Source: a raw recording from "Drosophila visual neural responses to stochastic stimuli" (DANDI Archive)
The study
The authors alter ion channel expression in single cell types of the fly's motion-detection circuit and ask how the timing of excitatory and inhibitory inputs relates to the speed tuning of motion detection. T4 (light edges) and T5 (dark edges) are direction-selective; T4 receives excitation from Mi1 and Tm3 and inhibition from Mi4 and CT1.

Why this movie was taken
It is one of many recordings made to compare manipulated flies with genetic controls, not chosen for its content. By its label (T4T5_GC6f_Mi1) this female is a control: Mi1 driver, no manipulation. Two-photon imaging (930 nm) of T4 and T5 in the optic lobe of a living fly; GCaMP6f brightens as calcium rises. Left: fluorescence, fixed contrast. Right: dF/F against each pixel's 25th percentile in this clip, -36.3% (black) to +681.7% (white), dim pixels damped. The clip covers 0 to 59.69 s (raw frames 1-780 of 11199), four raw frames averaged per movie frame, about 0.31 s apart at the stated 13 Hz (the series header says 3 Hz, taken as an error). Brief events are blurred. Visual stimuli were used, but their content and times here are not stored. Stripes or uniform flicker are probably stray stimulus light. Frames appear already motion-corrected; black margins and jumps may remain, and one raw frame was moved back. Bleaching is uncorrected; scale and orientation are unknown.

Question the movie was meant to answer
Does calcium signal in the imaged T4 and T5 neurons change during the clip, and if so where, when and for how long?

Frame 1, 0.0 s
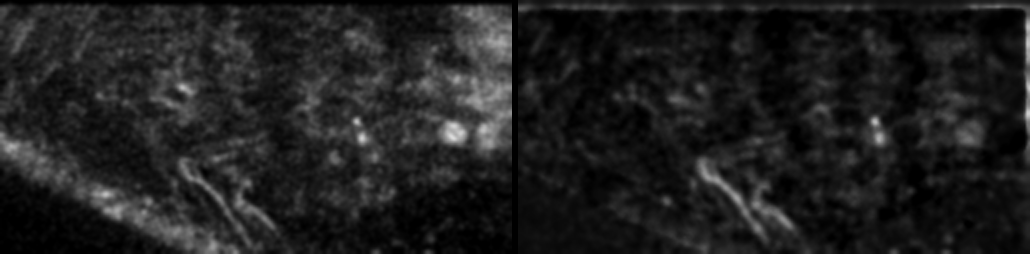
T4 and T5 are the fly's first strongly direction-selective neurons. From other work, T4 dendrites in medulla layer 10 combine Mi1 and Tm3 excitation with Mi4 and CT1 inhibition, offset in space and time, so that light edges moving one way drive them best. T5 does the equivalent for dark edges in lobula layer 1. Both send axons through the second optic chiasm to the four direction layers of the lobula plate, and their cell bodies lie in the cortex beside it (PMC6361130, PMC6797552). This control fly carries the Mi1 driver without a manipulation, so its T4 and T5 should respond normally, with GCaMP6f brightening as calcium rises.

That layout can be made out here. The oblique, grainy tissue border is probably a sheet of dendrites (medulla layer 10 or lobula layer 1), the faint parallel strips farther in are probably the lobula plate layers, and the rounded profiles beyond the last strip are probably cell bodies. Most of this tissue is dim. Thin, branching fibres near the border, perhaps T4/T5 axons, and a pair of small puncta among the layers, perhaps terminals, stand well above their reference level, so calcium may already be raised there. The cell bodies and dendrite sheet are bright but little raised. One frame cannot separate activity from anatomy.

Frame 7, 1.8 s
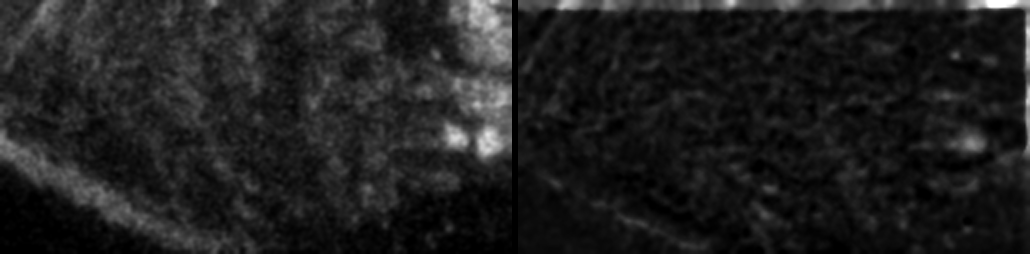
A local calcium rise in a few T4/T5 axons and terminals is probably ending. The thin branching fibres are still bright at 0.3 s, lose their signal by about 0.6 to 0.9 s and do not return by 1.8 s. The paired puncta fade sooner, mostly by 0.3 s, when a few other small spots nearby show briefly. This would be the tail of a response that began before the clip, as pumps and exchangers clear calcium and GCaMP6f dims over hundreds of milliseconds.

The cell bodies and the background texture of the neuropil look the same at 0.3 s, with the fibres bright, as at 0.6 to 1.5 s, with the fibres gone. That favours a true calcium fall over the fibres slipping out of focus. The first frame matches its successors less well, so a small movement may have added to the very first step.

By 1.8 s the tissue has shifted, outlining the border in dF/F, so the rise at one rounded profile is not clear activity. No broad T4/T5 response appears.

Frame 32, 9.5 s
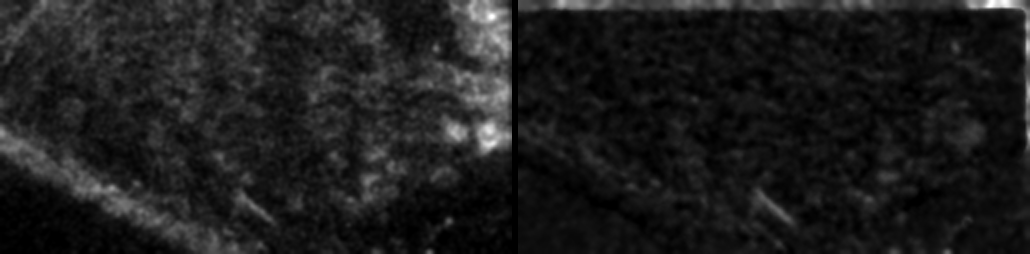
The brain moves through the focal plane and back, and then a single T4/T5 neurite brightens in the settled tissue. One rounded profile, probably a cell body, is much brighter from about 2 to 6 s while its neighbour nearly vanishes, then by 7 to 8 s both are visible again and the first has dimmed. Opposed activity in two cells could do this, but a small punctum nearby is also missing from 3.1 to 5.5 s and returns, while fine oblique fibres near the border become clearer and the texture of the neuropil and of the other cell bodies changes too. One change of plane explains all of these, so the strong dF/F in the profile need not mean raised calcium.

From about 7.7 s the slice holds still. At 9.2 to 9.5 s, more than a second later, a short, straight process stands out near the dendrite sheet while the cell bodies and background stay as they were. It is probably an axon whose calcium has begun to rise, and the timing speaks against refocusing.

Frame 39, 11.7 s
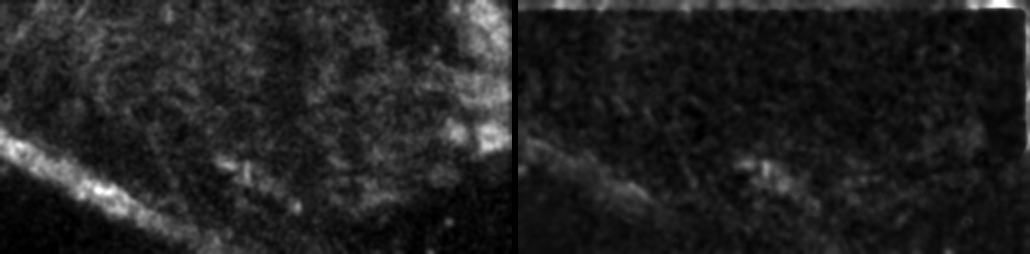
T4 and T5 begin a response that spreads through the lobula plate. A cluster of varicosities in the layer nearest the cell bodies brightens at 9.8 s and fades over about 0.7 s. The straight process stays bright to 11.1 s, when a single spot beside it flares to more than three times its resting level and decays over about 0.9 s, as calcium clearance and GCaMP6f would produce. By 11.4 to 11.7 s the straight process gives way to a beaded, branching structure a little farther from the lobula plate's free margin, and the dendrite sheet at the border rises to about 60% above rest.

The cell bodies and the background between the bright structures do not change through this sequence, so the slice is holding still. Neighbouring axons and terminals are probably switching on one after another, as expected if a moving edge crosses the visual field and T4/T5 report it in their retinotopic map. The stimulus itself is not recorded, so the edge is a guess.

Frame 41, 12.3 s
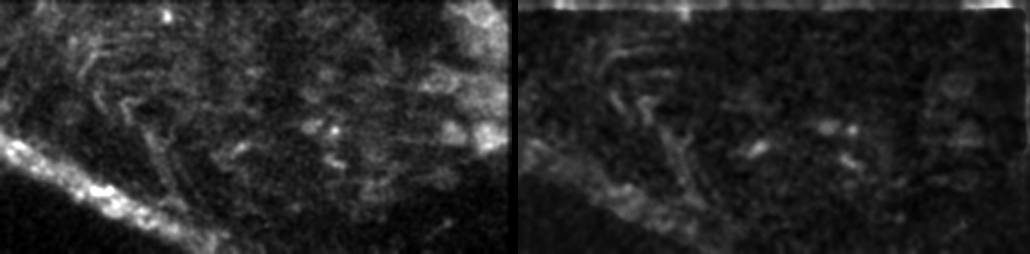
The T4/T5 response now sweeps across the lobula plate and into the fibres and dendrites that feed it. Signal in the terminals keeps moving away from the free margin: the beaded structure of 11.7 s gives way by 12.0 s to a short bright process and a second one in the next layers, and by 12.3 s puncta farther along have joined while the first ones dim. Different cells taking turns would look like this. No single neurite has to change its shape, because each shape is another neurite.

Meanwhile fine fibres light up in the chiasm, and by 12.3 s one set runs from the dendrite sheet up to a bend and on toward the layers, the course expected of T4 or T5 axons. The dendrite sheet brightens along its length and peaks at about twice its resting level at 12.3 s. Dendrites, axons and terminals rising within a second of one another fits calcium in active cells. The cell bodies hold their appearance, so a depth shift is an unlikely cause. Part of the motion-detecting population is responding, not just a few isolated neurites.

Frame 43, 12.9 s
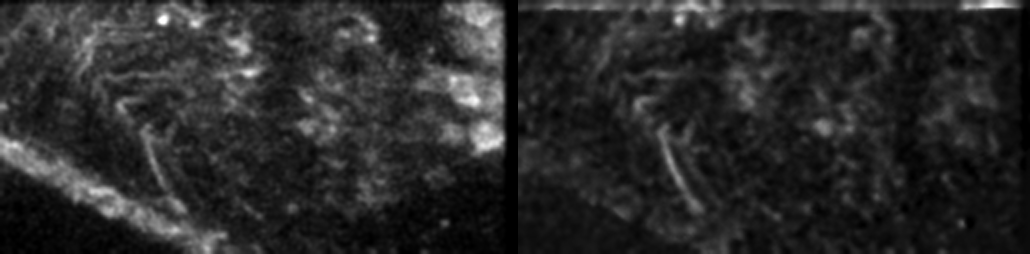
The T4/T5 response reaches its widest extent so far. By 12.9 s terminals are raised in all four lobula plate layers, most strongly at the end away from the free margin, where the blotchy patches are probably groups of boutons. The earlier spots near the margin have faded, so activity has crossed the map in about two seconds. Several bent axons run in parallel from the dendrite sheet through the chiasm, and one is now a sharp, straight line.

The dendrite sheet has already passed its peak and falls from about twice its resting level to roughly 65% above it, while axons and terminals keep rising. Dendrites going first and terminals following suits signals travelling through the cells, although GCaMP6f and the blurring of four raw frames hide the true delays.

The tissue also slips slightly here. One of the paired cell bodies dims and another sharpens, so some small changes in texture are movement. The slip is too small to create an orderly sweep through all four layers. No stimulus times are stored, but a moving edge crossing the visual field is the likeliest cause.

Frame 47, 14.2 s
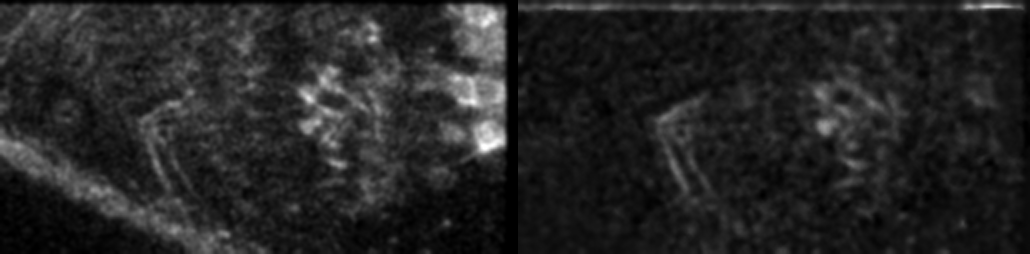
The terminals of the third lobula plate layer, counted from the chiasm, now carry the T4/T5 response. From 13.2 s a group of boutons there brightens and stays raised to 14.2 s, with a weaker rise in the fourth layer, while the patches in the second layer have faded by 13.5 s. From other work each layer holds one direction subtype (PMC6361130), so a layer that outlasts its neighbours may mean that its preferred direction is still being driven, or that these cells load and clear calcium more slowly.

Two bent axons run side by side from the dendrite sheet and stay bright for the same second, so they are probably among the fibres feeding these boutons. Boutons surround a dark gap by 14.2 s, perhaps an unlabelled process that they contact. The dendrite sheet has dropped to about 20% above rest.

The small slip of the tissue finishes early: one cell body stays dimmer and another brighter, and the slice then holds while the boutons remain raised. Refocusing may therefore have altered outlines at the start but does not explain the lasting signal.

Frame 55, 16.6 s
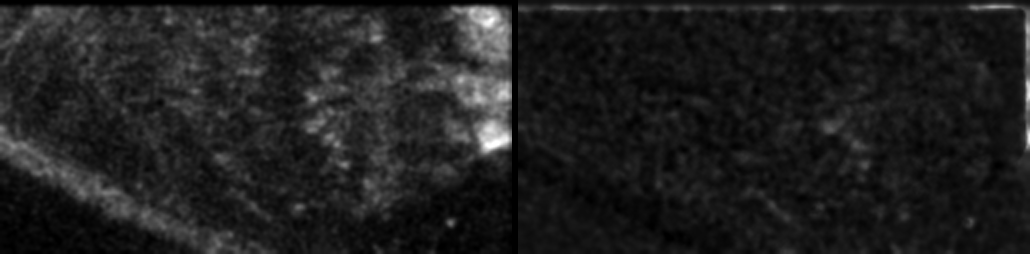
The response in the third layer fades, ending a calcium rise of roughly 3 s in these T4/T5 terminals. The boutons stay raised to about 15.4 s, lose half of their signal by 16.0 s and most of it by 16.3 s, with a faint remnant at 16.6 s. The paired axons dim over the same period, leaving mainly their bend by 15.7 s and almost nothing by 16.3 s. Axons and the terminals they may feed returning together is what clearance of calcium from active cells would produce.

The tissue itself is steady: the background texture matches the calm that follows, and the bouton outlines remain visible in fluorescence at rest, so these terminals have not left the plane. Small changes in which boutons are brightest are better read as individual cells fading at different times.

The dendrite sheet is back at its reference level by 16.6 s, and so is most of the neuropil. The bright dF/F strip beside the rounded profiles is a shifted image margin, not activity.

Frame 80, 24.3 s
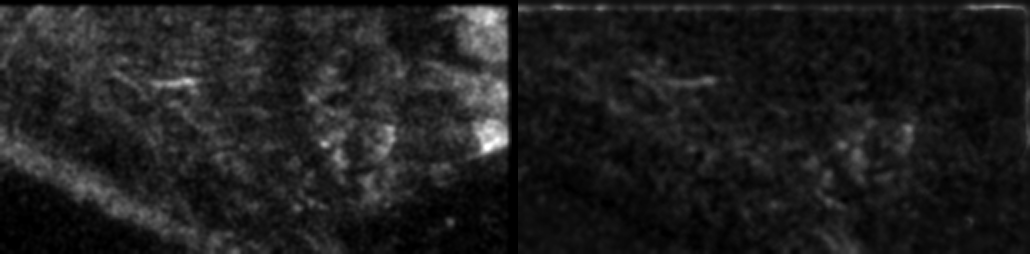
T4 and T5 fall quiet and then respond a second time, in a different part of the map. A brief rise in one third-layer bouton and a thin process at 18.2 s fades within about 0.6 s, and at 20.3 s dF/F is almost flat. From 21.5 s boutons along the fourth layer, the one nearest the cell bodies, brighten near the free margin. They grow for about 1.5 s into a compact, intense cluster at 23.1 s and are nearly gone by 23.7 s. Cells of one direction subtype driven together could do this.

At 24.0 to 24.3 s activity reappears farther from the margin, in third- and fourth-layer boutons around a dark gap, while an axon lights up on its way into the first layer. The spread again runs away from the margin.

The cell bodies and background do not change at any point, so these are calcium signals rather than new slices of tissue. The dendrite sheet stays at rest, unlike at 12 s. The active cells may therefore have their dendrites outside this plane, for example T5 in the lobula, but that is a guess.

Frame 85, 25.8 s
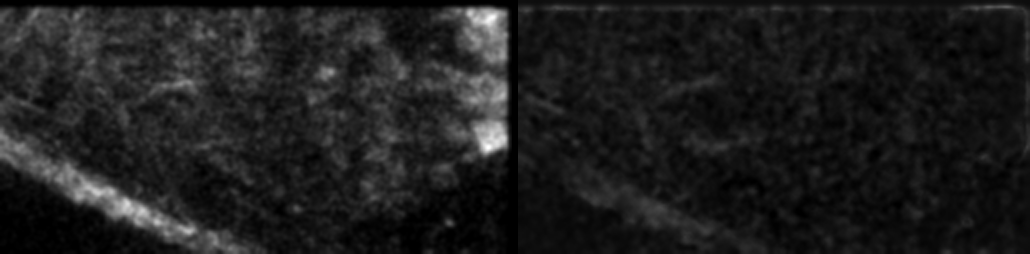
The second T4/T5 sweep runs to the far end of the lobula plate and ends. The fourth-layer boutons around the dark gap brighten further at 24.6 s and fade by 24.9 s. Second-layer terminals at the opposite end from the free margin rise at 24.9 s, and by 25.2 s the remaining signal in the fourth layer lies there too. Activity thus crosses the map in under a second and dies out behind itself, as GCaMP6f would report for cells driven briefly in turn.

The thin axon entering the first layer is brightest at 24.6 s, shows a bent end by 25.2 s and dims by 25.8 s. The bend is probably a neighbouring stretch or a second axon whose calcium rises slightly later.

As the terminals fall quiet, the dendrite sheet begins to brighten, from about 15% above rest at 25.2 s to 55% at 25.8 s. Cell bodies and background remain unchanged, so this is a separate, delayed calcium rise in dendrites, probably of other cells than those just active in the layers.

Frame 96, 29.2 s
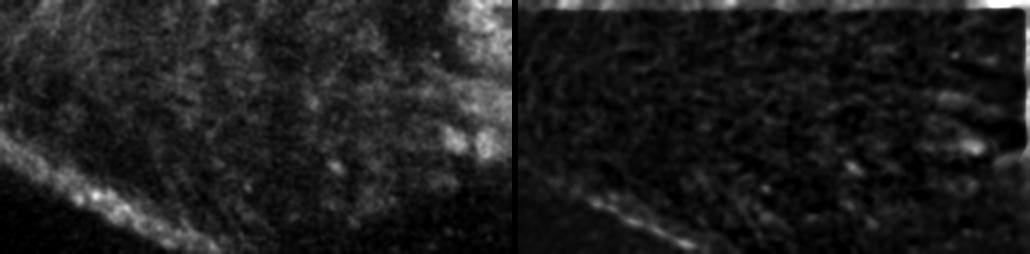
The dendrite sheet holds a slow T4/T5 response while the lobula plate layers go quiet, and then the brain jerks. Signal in the sheet peaks at about 65% above rest near 26.5 s and declines over seconds, still about 40% up at 28.6 s. The bright grains along the sheet are probably small dendritic segments or swellings. So slow a decay is longer than GCaMP6f alone would give and suggests prolonged input, while the axons and terminals in this plane show little. A thin axon left over from the sweep fades by 27.1 s.

At 29.2 s the tissue moves. The border lights along its outer edge only, and the cell bodies show bright dF/F beside dark areas they have left. A calcium rise would brighten them in place, so they moved. Two adjacent cell bodies are visible again as they were near 10 s, and the slice matches that earlier one closely, so the brain has changed depth as well as position. A spot in the third layer brightens with the jump and is only a weak calcium candidate.

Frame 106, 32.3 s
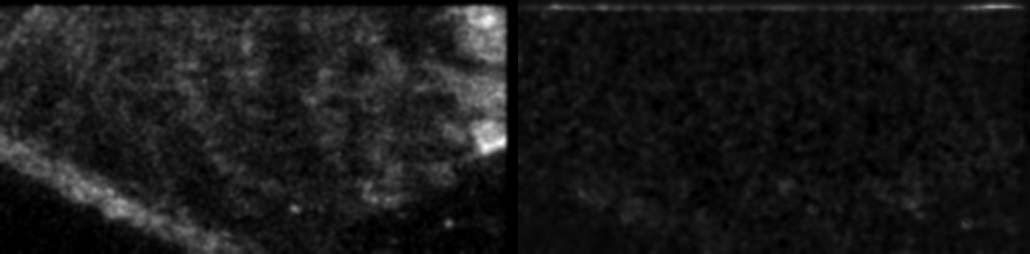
The brain settles back toward its usual position, and the T4/T5 terminals stay near their low reference level. The raised dF/F at the cell bodies and the dark areas beside them weaken together from 29.2 to 30.2 s and are nearly gone by 30.8 s. Calcium clearance would dim the bright areas but would not refill the dark ones, so this supports the movement reading. The extra profile also dims as its neighbour regains strength, as one cell body leaves the plane.

The spot in the third layer is lost by 29.8 s, before the displacement is undone. A brief local calcium rise could decay that fast with GCaMP6f, but a small depth change remains possible. The dendrite sheet finishes its slow decline, loses its bright grains by 31.4 s and is about 10% above rest at 32.3 s, when dF/F elsewhere is almost flat. A small cluster near the free margin is only faintly raised, too weak to call activity. Quiet terminals could mean no effective motion stimulus, but its timing is unknown.

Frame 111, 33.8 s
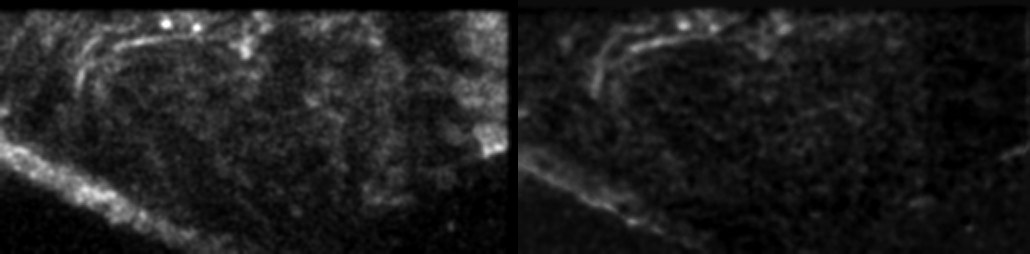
T4 and T5 start another response, this time at the end of the lobula plate away from its free margin. After calm through 33.2 s, a curved axon and boutons in the first three layers rise at 33.5 s and are much brighter by 33.8 s, with two intense puncta probably marking terminals. The dendrite sheet rises with them, by about 50% on average and more at one end. Cells driven together would raise calcium in dendrites, axons and terminals within a fraction of a second, as here.

One of the four exposures averaged at 33.8 s is displaced and partly blank. That accounts for the sharp outer line on the sheet and for the cell bodies dimming by about a quarter. It does not account for the new axon, which was already present at 33.5 s while the tissue matched its resting appearance.

The 12 s response began near the margin, so this one probably comes from a different edge or direction. Much of the neuropil nearer the margin is still at rest.

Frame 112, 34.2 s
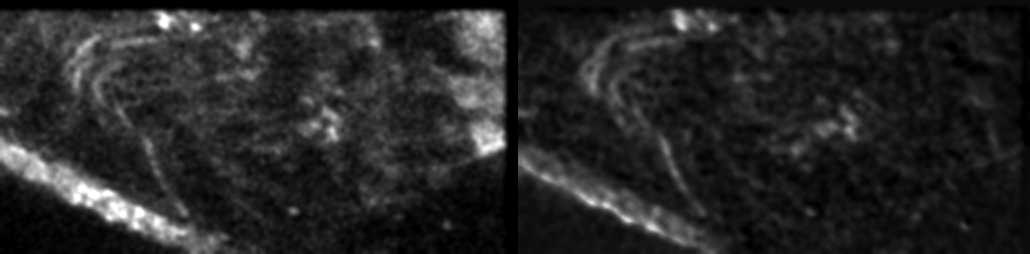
The T4/T5 response spreads over dendrites, axons and terminals at once. The dendrite sheet reaches about 2.3 times its resting level along its whole length and resolves into bright grains, probably dendritic swellings of many cells. A pair of axons now runs without a break from this sheet up to the bend in the chiasm and on into the layers. That path, lit from end to end, supports reading the smooth fibres as T4 or T5 axons rather than tracheae. The segment nearest the sheet was dark at 33.8 s, so additional axons have joined.

In the third lobula plate layer a compact group of boutons rises partway toward the free margin, while the second-layer patch at the far end fades. Activity is therefore moving along the map toward the margin, the reverse of 12 s.

The cell bodies look as they did at rest, so movement explains little of this. Such strong dendritic signal suggests that many of the active cells have their inputs in this sheet; if it is medulla layer 10 they are T4, though a marker would be needed to be sure.

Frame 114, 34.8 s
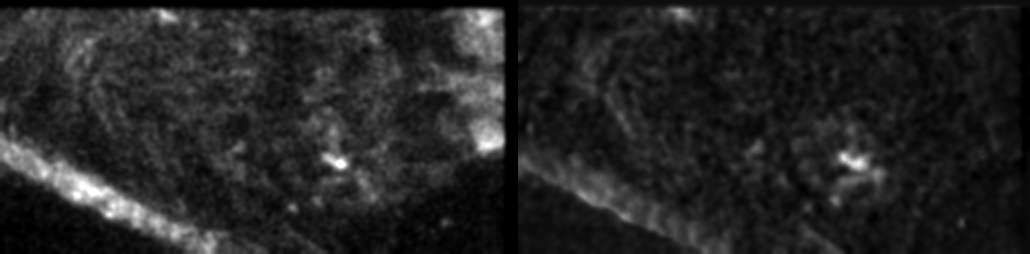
The T4/T5 sweep continues through the third lobula plate layer toward the free margin. At 34.5 s a group of boutons partly surrounds a dark gap, and by 34.8 s the brightest signal has moved on to a compact, intense pair closer to the margin, with an arc beside it beginning to rise. The first boutons have not vanished: about 40% of their added signal remains after 0.3 s, much as GCaMP6f decay would leave. A moving edge exciting neighbouring T4/T5 columns in turn would produce this pattern, since the lobula plate keeps the map of the visual field.

Behind the front, terminals in the first two layers and the axons that lit first are fading. The bundle briefly separates into several strands, probably neighbouring axons at different stages of their calcium rise. The dendrite sheet starts to fall but is still about twice its resting level.

Cell bodies hold their shape and brightness, so no depth shift is needed. The opposite order at 11.4 to 12.9 s now reads as a sweep in the other direction.

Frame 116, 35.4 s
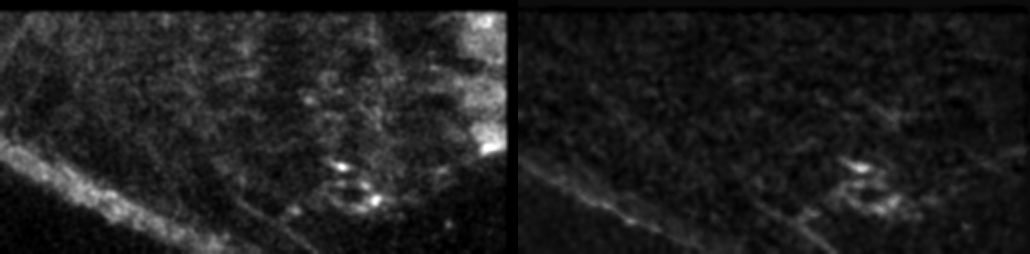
The T4/T5 sweep arrives at the free margin of the lobula plate. By 35.1 s the axons and terminals that responded first have faded, and a hooked fibre lights up near the margin. By 35.4 s a straight fibre with a short side branch is the clearer one, and these are probably neighbouring axons rather than one fibre changing form. In the third layer the intense pair narrows to one elongated bouton that remains raised, and activity now extends into the fourth layer, where a beaded ring surrounds a dark gap with a bright bead at its end.

The front has crossed from the far end to the margin in about 2 s. The dendrite sheet drops from roughly 80% to 50% above rest, so input to its dendrites is falling while the last terminals in the path are still loading calcium.

The cell bodies and background are unchanged. Boutons ringing a gap recur at different places along the layers, so this is probably a common arrangement of T4/T5 terminals around an unlabelled process, not the same arbor revisited.

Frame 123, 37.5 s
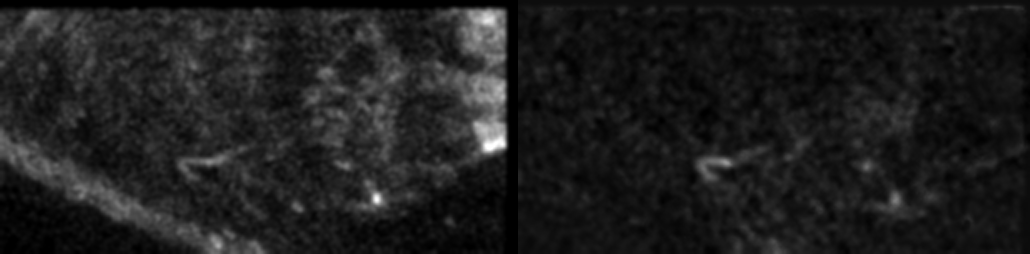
Terminals near the margin sustain the T4/T5 response after the sweep has passed. The elongated third-layer bouton stays raised from 34.8 to 36.9 s and then falls quickly, close to rest by 37.5 s. The bright bead in the fourth layer peaks near 35.7 to 36.0 s at about three times its resting level and is still more than twice that level at 37.5 s, so the two do not dim together. Continuing calcium entry, followed by clearance and slow GCaMP6f decay, explains such plateaus. Different ends would come from cells driven for different times.

The hooked fibre seen at 35.1 s is back at 35.7 s in the same place, as expected if neighbouring axons brighten and fade separately. A short oblique axon is strongest at 36.6 to 36.9 s, and a bent axon entering the first layer emerges at 36.9 s and is clear by 37.5 s. These suggest a further, smaller response in other cells.

Cell bodies and background match the quiet periods throughout, so a focus shift is not needed.

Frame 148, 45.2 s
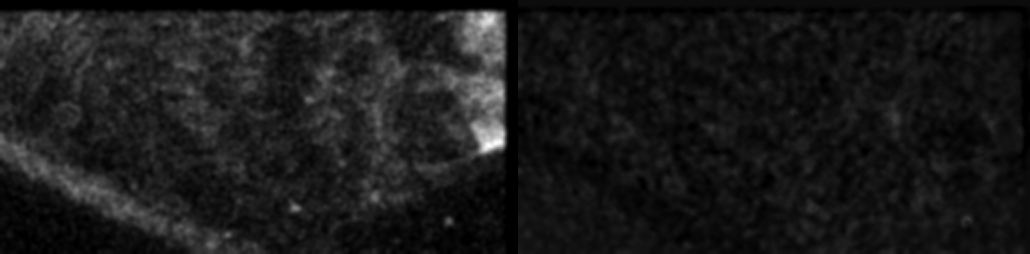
The T4/T5 response dies away and the population enters its longest calm so far. The bent axon in the first layer peaks at 37.8 s, keeps one visible arm by 38.8 s and is a trace at 40.0 s. Its two arms may belong to axons that stopped at slightly different times. The fourth-layer bead has a second small peak at 37.8 s and then falls smoothly, from about three times rest to twice rest near 39.7 s and close to rest by 41.2 s. So gradual a decline in a steady slice suggests slow removal of a large calcium load, perhaps with some continued input, rather than the bead leaving focus. A neighbouring punctum and the cell bodies persist throughout.

From 41.2 to 45.2 s dF/F stays almost flat. The tissue keeps the same texture that it had during the response, so the calm means low calcium rather than a return to another depth. A ring-like profile near the border, probably a cell body with indicator excluded from its nucleus, is visible without a clear calcium rise. One faint patch at 45.2 s is too weak to call activity.

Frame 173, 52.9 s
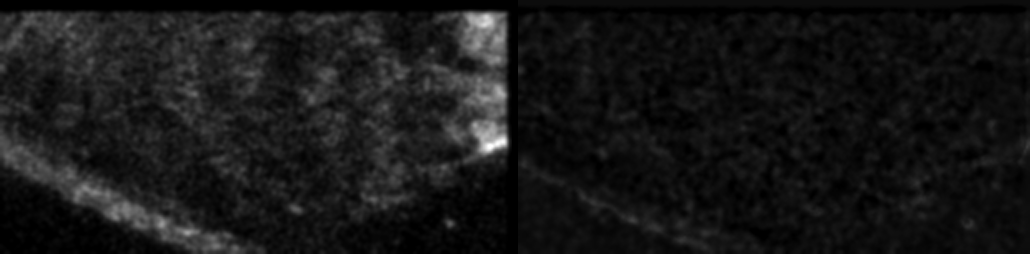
T4 and T5 respond again, more sparsely, and the dendrite sheet follows. From 46.2 to 47.4 s activity runs through the chiasm axons and the third-layer boutons toward the free margin. The leading terminals are brightest at 46.8 to 47.1 s, while separate third- and fourth-layer boutons farther from the margin stay raised to about 47.7 s. A pair of bent axons sharpens to one bright bend by 47.4 to 47.7 s and is gone by about 48.3 s. Cells taking turns as an edge passes would explain this, and the direction is that of the 34 s sweep.

The dendrite sheet was at rest during most of this and begins to rise at 47.4 s. It reaches about 40% above rest at 49.2 s with bright grains and declines until about 52 s. The same order, layers first and sheet later and slower, occurred at 24 to 29 s. A short axon in the first layer stays lit from 49 to 50.5 s.

The cell bodies and background are steady, so these are calcium changes. By 52.9 s dF/F is nearly flat except along the border's outer edge, where a small displacement may remain.

